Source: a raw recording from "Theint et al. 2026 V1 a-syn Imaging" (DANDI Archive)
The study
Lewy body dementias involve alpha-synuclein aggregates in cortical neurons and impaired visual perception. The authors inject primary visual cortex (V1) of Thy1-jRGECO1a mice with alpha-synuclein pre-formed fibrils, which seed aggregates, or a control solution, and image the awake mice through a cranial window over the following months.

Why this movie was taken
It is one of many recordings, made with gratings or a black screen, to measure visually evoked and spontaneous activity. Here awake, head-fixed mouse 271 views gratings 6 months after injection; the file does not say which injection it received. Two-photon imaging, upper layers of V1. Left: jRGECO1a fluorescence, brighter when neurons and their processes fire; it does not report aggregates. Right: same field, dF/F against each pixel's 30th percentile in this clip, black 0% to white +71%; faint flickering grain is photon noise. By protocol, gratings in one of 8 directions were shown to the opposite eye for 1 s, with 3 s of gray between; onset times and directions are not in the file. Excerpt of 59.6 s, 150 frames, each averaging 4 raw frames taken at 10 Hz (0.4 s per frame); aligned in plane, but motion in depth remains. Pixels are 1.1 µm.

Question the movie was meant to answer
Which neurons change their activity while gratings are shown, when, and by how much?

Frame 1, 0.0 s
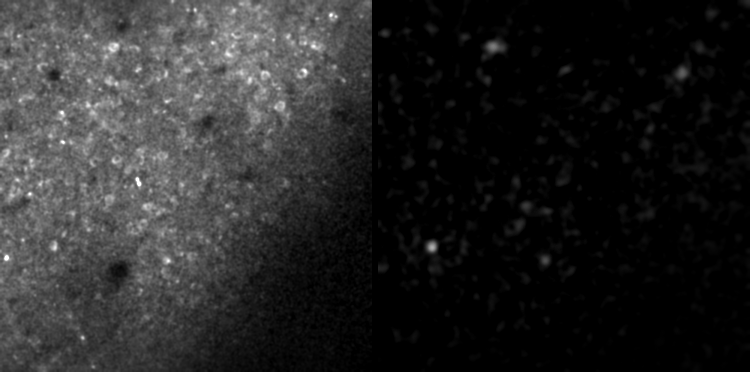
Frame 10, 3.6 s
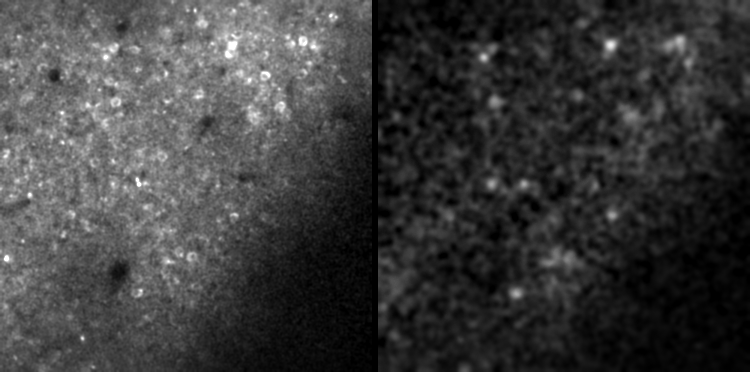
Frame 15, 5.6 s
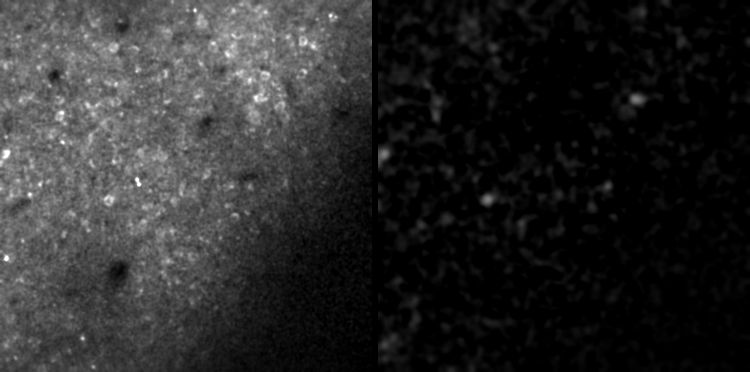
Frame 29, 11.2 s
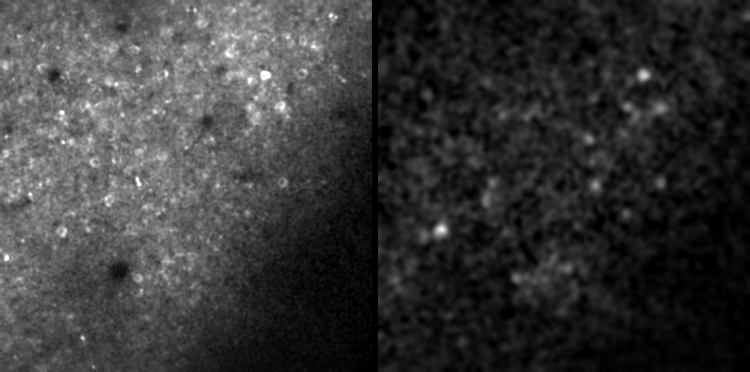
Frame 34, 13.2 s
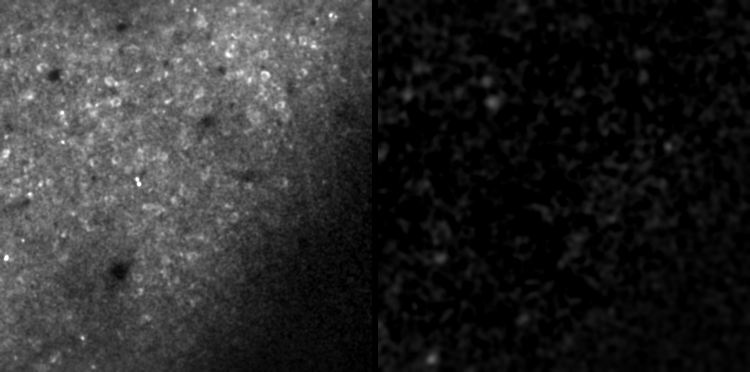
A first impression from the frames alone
Deep silences cluster after the recurring screen light, and most activity comes before it. Frames: the quietest sampled frames (5.6, 10.0, 13.6, 22.0, 30.4, 34.0, 37.6, 45.6, 57.6 s) fall about 1.6 to 2.4 s into the 4 s cycle, whereas the light comes at about 0.8 to 1.2 s. Strong group responses mostly fall between about 2.4 s and the next light. Inference: the light lasts about two frames (0.8 s), which matches the 1 s grating better than the 3 s gray. If it is the grating, most of these cells are suppressed during or after it and fire in gray or before it, as by surround suppression, rebound or anticipation. If the light marks something else, the response outlasts a 1 s grating. Either reading is unexplained.

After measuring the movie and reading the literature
Cortex goes quiet after each screen light
In one mouse, a screen light returns about every 4 seconds; just after it begins a few visual-cortex cells fire briefly while activity across the field drops below the level seen with a black screen, then returns to that level before the next light.

First, what could not be tested: the file has no grating times, no pupil or running record and no injection identity, so what the light marks and why activity drops are inferences.

What is seen is firm for this minute of one mouse. A uniform light returns every 4.01 s, lasting about 0.75 s, with 1.0 s at the edge of the bootstrap range. Active cell bodies fall from 10.4 to 4.5 per frame, in 13 of 14 cycles; neuropil falls in 12 of 14. The quiet begins in cell bodies about 0.4 s after the light comes on, earlier than the first reader judged, and neuropil is lowest later. Uniform light cancels in the cell-body measure, and cycle-locked in-plane motion is at most 0.2 px. Depth motion and blood absorption are not measured directly.

Is this a silence, or is the rest of the cycle raised? The same field was filmed with a black screen. At 250 sites chosen blind to activity, 1.36% are active after the light, 2.51% late in the cycle and 2.13% with the black screen. The first differs from black screen (p=0.002); the late level does not (p=0.13), at any of three thresholds. So activity falls below its spontaneous level and comes back.

Cells differ. Of 206, 34 are reduced and 10 raised in the post-light bins. Selected on half of the cycles, 26 of 27 reduced and 12 of 14 raised selections keep their sign in the other half. A brief rise in a few cells just after light onset is what a stimulus does, so I put 60% on the light being the grating.

One result went against me. Within the late plateau 14-16 of 206 cells still prefer particular moments, where chance gives about 2. Slow recovery could do this, but so could a grating late in the cycle, which I now rate at 25%. Anticipation is unlikely: event onsets do not rise towards the light (p=0.12), though some plateau cells favour its end. Rebound was tested and not supported (p=0.48).

The pattern did not repeat in either of two other grating movies: mouse 15 is excited at its phase, mouse 123 is weak and two-humped. Three of three black-screen movies lack it in active cells. Nothing can be said about alpha-synuclein.

The source paper could not be opened. The nearest paper opened, on familiar gratings in layer 4, reports lowered signals too; what remains new is only a same-field example in upper layers. I read it as a known kind of response.

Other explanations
(1) Grating late in the cycle, light another screen event, so late activity is evoked; about 25% (raised). For: the 14-16 cells with a preference inside the plateau, large late groups, and a rough match to mouse 15's response phase if stimulus and acquisition start together, which I assumed. Against: late activity does not exceed black-screen level (p 0.13-0.35), single-bin late preferences failed split-half (a weak test for broad responses), and plateau preferences split between its early and late ends, as slow recovery would also give. It would still leave activity below black-screen level after the light unexplained. (2) Anticipation; about 5%. Neuropil climbs from bin 5 to 9 and 7 of the 14 plateau-preferring cells favour bins 0-1, but event onsets do not rise (p=0.12). (3) Rebound, as an addition; about 5%. Tested: onsets in bin 6 exceed bins 7-1 in only 9 of 14 cycles, p=0.48; not supported. (4) Light contamination; under 5%: uniform light cancels in surround-subtracted somata and the dip outlasts it. (5) Motion; under 5%: cycle-locked in-plane residual is at most 0.2 px and displacement does not follow activity (r=-0.06); frame-to-mean correlation is not worse in quiet bins. Motion in depth is not excluded directly. (6) Haemodynamic absorption could deepen the 3% neuropil dip, hardly the halving of somatic events.

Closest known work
Nearest opened: PMC6971207 (passages): layer 4 calcium responses to a familiar grating fall, in one measure to about zero or below (-0.18%), with brief early firing then suppression discussed. Same: lowered V1 calcium signal with gratings. Differs: layer 4, phase-reversing stimuli, comparison across days. Left as new here: only a one-mouse example in upper layers, with a same-field black-screen comparison. PMC4537103 (opened): grating flash evokes early and late activity, the late one lasting about 2 s. Differs: 17-50 ms flash, and late reactivation, whereas late activity here is not above black-screen level. PMC10849505 (opened): some V1 cells ramp towards the end of an 800 ms gray gap; no population rise in onsets here. Stimulus-suppressed and suppressed-by-contrast V1 cells are established knowledge to me; checks returned no open paper centred on them. PMC10727357, PMC7574469 (opened, no match), PMC5289925 and PMC8643497 (opened, nothing relevant).

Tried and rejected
Rebound: tested, p=0.48. Purely unstructured plateau: rejected, 14-16 of 206 cells have a preference in it. My earlier claim that no late-preferring cells exist was too wide and is withdrawn. Black-screen comparison with sites picked from one recording was biased and mixed (one of two gave p=0.07), replaced by activity-blind sites. Affine offset/gain split: offset and gain anticorrelated in every movie. Dark residual is also significant in mice 15 and 123 (p 0.008, 0.0002) but no clean light is claimed there. Trial-pair correlation: uninformative. Bright-speck control clips. PROCESSING: dF/F baseline, percentile and dark display come from the clip, so black right-panel frames exaggerate silence, but my counts use the left panel. Averaging 4 raw frames blurs timing to 0.4 s and cannot create a 4 s rhythm. The clip is 1 minute of a 150 s recording; both halves show the dip, the rest is unseen.

